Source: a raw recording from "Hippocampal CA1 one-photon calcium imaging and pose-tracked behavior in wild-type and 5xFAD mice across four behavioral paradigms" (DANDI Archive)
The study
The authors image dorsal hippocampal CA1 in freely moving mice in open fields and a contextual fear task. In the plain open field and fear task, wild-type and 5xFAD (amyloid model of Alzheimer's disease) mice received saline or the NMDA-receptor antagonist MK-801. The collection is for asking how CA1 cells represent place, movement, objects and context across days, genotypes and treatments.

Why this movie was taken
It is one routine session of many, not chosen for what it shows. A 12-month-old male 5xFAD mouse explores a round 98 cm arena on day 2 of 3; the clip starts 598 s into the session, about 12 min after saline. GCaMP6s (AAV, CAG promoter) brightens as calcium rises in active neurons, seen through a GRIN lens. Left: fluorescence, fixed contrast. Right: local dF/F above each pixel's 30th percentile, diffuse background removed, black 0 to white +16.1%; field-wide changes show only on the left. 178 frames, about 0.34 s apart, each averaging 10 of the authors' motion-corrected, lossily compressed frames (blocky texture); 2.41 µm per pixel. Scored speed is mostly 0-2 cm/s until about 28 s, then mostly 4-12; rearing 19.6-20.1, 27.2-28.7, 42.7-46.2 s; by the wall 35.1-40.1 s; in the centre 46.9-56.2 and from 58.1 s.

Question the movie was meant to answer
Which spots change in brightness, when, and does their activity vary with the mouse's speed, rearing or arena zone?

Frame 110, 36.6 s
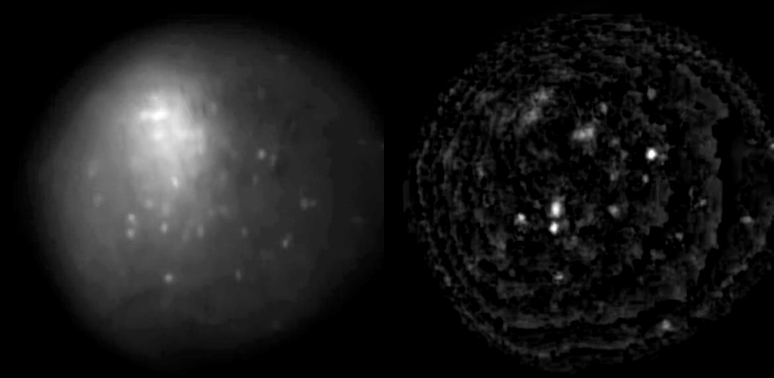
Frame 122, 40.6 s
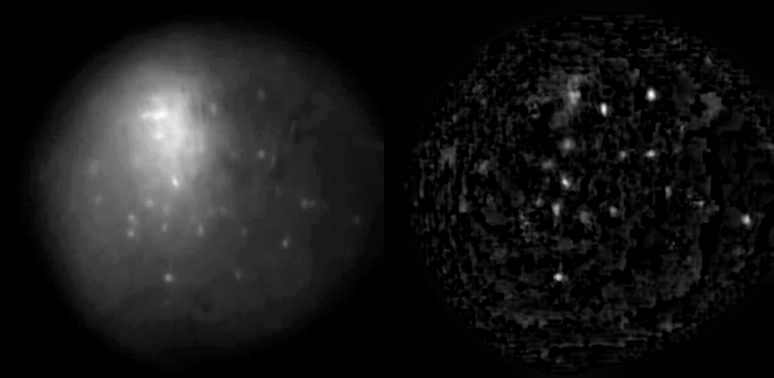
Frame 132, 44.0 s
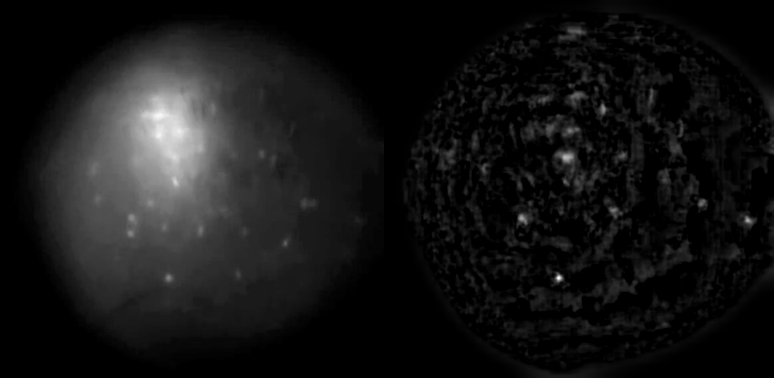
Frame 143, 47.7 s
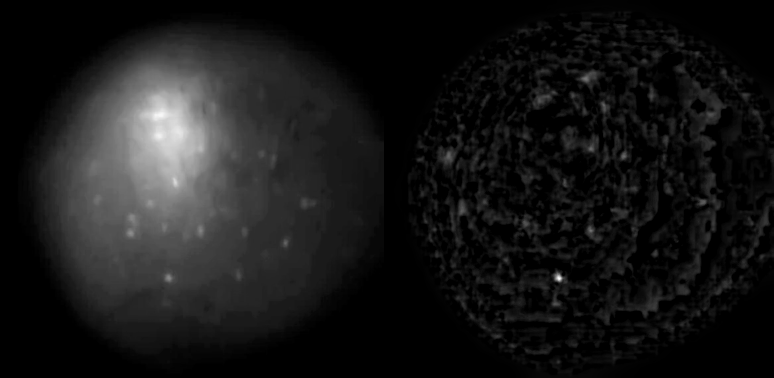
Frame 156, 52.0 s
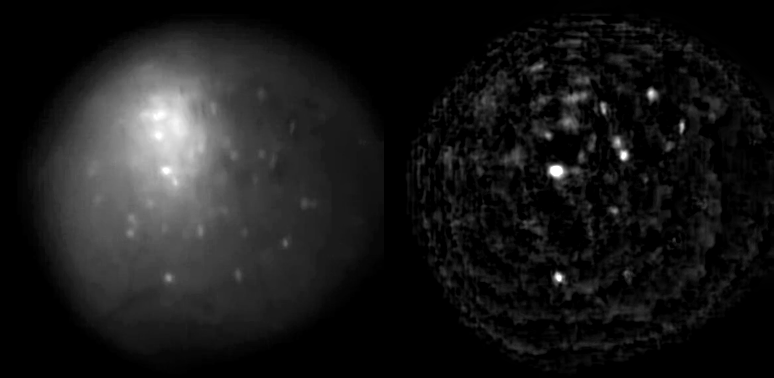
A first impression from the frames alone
The same loose group of cells is active in two walking periods, with a gap when the mouse stops. Seen: sites that the notes treat as separate events line up across the contact sheets. The elongated cell beside the dense region is bright at 37.3-42.3 s, faint at 45.7-47.7 s, present again at 50.7-57.4 s and bright at 59.1 s. The upper of the two outer cells is bright at 40.6-42.3 s and again at 49.0-54.1 s. The second outer cell and the lower member of the close pair are faint around 40-44 s and stronger from 49 s. None stands out while the mouse is mostly still before 28 s. The gap falls in the third rear and near-stop. Established: walking-related theta input and place fields can recruit CA1 cells together. Inference: these cells may form a movement-gated or location-gated group. The first period is at or after the wall and the second is mostly in the centre, so zone alone is a poor explanation. The field-wide glow dips in the same gap, so shared background must be excluded.

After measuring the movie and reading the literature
Two of four cells dim when mouse stops
Of four nearby brain cells said to brighten together in two walking periods, only two clearly do so and dim in the single pause between, and across 72 bright spots being active in the first period did not predict being active in the second.

First, what could not be tested or went against the claim. Whole-session demixing and a joint speed and position model cannot be run: there is one minute, one stop, no coordinates, and the stop coincides with a rear. The tests that could be run mostly fail the walking-group reading.

The cells are real local sources. Correlation among them survives three background annuli (mean r about 0.6) and image shift is at most 0.05 px in the gap, so glow and motion do not explain it. Averaging ten frames (0.34 s) is far too short to create gaps of seconds, and the traces come from the left panel, so the right panel's baseline and background subtraction did not make them. One-photon projection and lossy compression could still mix neighbouring light or distort small changes, and the 59 s excerpt supplies just one gap.

Only 2 of 4 cells show the pattern. A and B are strong before and after the stop and lower within it, A incompletely. C is weak at first (2.3 SD) and hardly changes in the gap; D is higher in the gap (4.1 SD) than before (1.9 SD) and keeps rising. B also rose at 20-24 s.

Walking is a poor gate. At 30-35 s the mouse walks at 6-12 cm/s and 0 of 4 cells pass 2 SD; after 28 s 0 of 4 correlate significantly with speed.

A test free of hand-picking asked whether spots active in the first period return in the second. Of 72, 15 were active in both, with 15.6 expected by chance. Spots dipping at the stop numbered 12 of 72, borderline against shifted data (p 0.053 or 0.11).

Evidence for some shared activity must be stated too. These four are the most correlated compact quadruple over the whole clip (p 0.008), partly because all are silent early: a step at 28 s lowers mean r from 0.67 to 0.47. After 28 s p is 0.003 if they had been chosen beforehand and 0.996 after full search correction; another quadruple containing D does exceed that null (p 0.008). Tight quadruples after 28 s appear in 5 of 5 other movies, including nearly immobile mice, so they need no walking.

I commit, at about 70%, to cells with different drives whose slow transients overlap; the drives are inferred. Nearest known is PMC10641898, with PMC6435325: CA1 calcium activity is higher in running than rest. PMC12933062 found no local clustering of place tuning. The record does not report this observation, and nothing new is left.

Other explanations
1) Speed or walking gate (about 5%). For: whole-clip speed r 0.65 (A), 0.61 (B), shift p 0.01 or less; A and B dip at the stop. Against: 0 of 4 pass 2 SD of the still-period noise at 30-35 s when 2-s mean speeds are 12, 6, 6 cm/s; after 28 s speed r 0.19, 0.23, -0.15, -0.13, 0 of 4 significant; B and C peak at 4-6 cm/s. Across spots whole-clip speed correlation slightly exceeds its null (0.204 vs 0.191), from 30 s it does not.
2) Shared place, heading or context drive in a subset (about 20%). For: whole-clip p 0.008, residual r 0.50, another tight late quadruple. Against: late split into pairs, staggered onsets, no recurrence across 72 spots. Position test not possible here.
3) Shared glow or out-of-focus light (about 2%). Against: three annuli agree.
4) Motion or defocus making the gap (under 2%). Against: gap shift at most 0.05 px, sharpness 3.23 vs 3.19 early and 3.24 after, though 3.49 just before; D rises in the gap.
5) Suppression by rearing. One event, untestable; B falls over about 3 s and A incompletely, as indicator decay could give.

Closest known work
Nearest: PMC10641898 (opened in part). Same: CA1 calcium event rate rises from rest to running, and correlated pairs are defined by circular shifts. Differs: head-fixed, GCaMP6f, hundreds of cells, many bouts. Nothing is left as new beside it.
PMC6435325 (opened in part): freely behaving mice; calcium event rates higher in run than quiet wakefulness. Differs: linear track, LFP.
PMC12933062 (opened in part): two-photon, open arenas; no local clustering of similarly tuned CA1 place cells. Differs: positions known, many cells.
PMC8775446 (opened in part): miniscope CA1 place cells in freely exploring mice; general background.
PMC9723144 (search abstract only): state-dependent hyperactivity in APP/PS1 mice; genotype not testable here.

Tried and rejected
Glow and motion or defocus rejected as causes. Speed gate rejected. Spots with two periods and a gap by a normalised threshold: 4 of 72 (B the only core cell), above a full-shift null (95% = 2) but p 0.064 when only the part after 28 s was rotated. The noise-scaled version gave 12 of 72, p 0.053 and 0.11: borderline, not clean negatives. 1-s difference correlations after 28 s weak (-0.08 to 0.26). Random-quadruple p values set aside because the cells were chosen for overlapping. Not run: CNMF-E demixing, whole-session correlation, position model; the data are not available here.

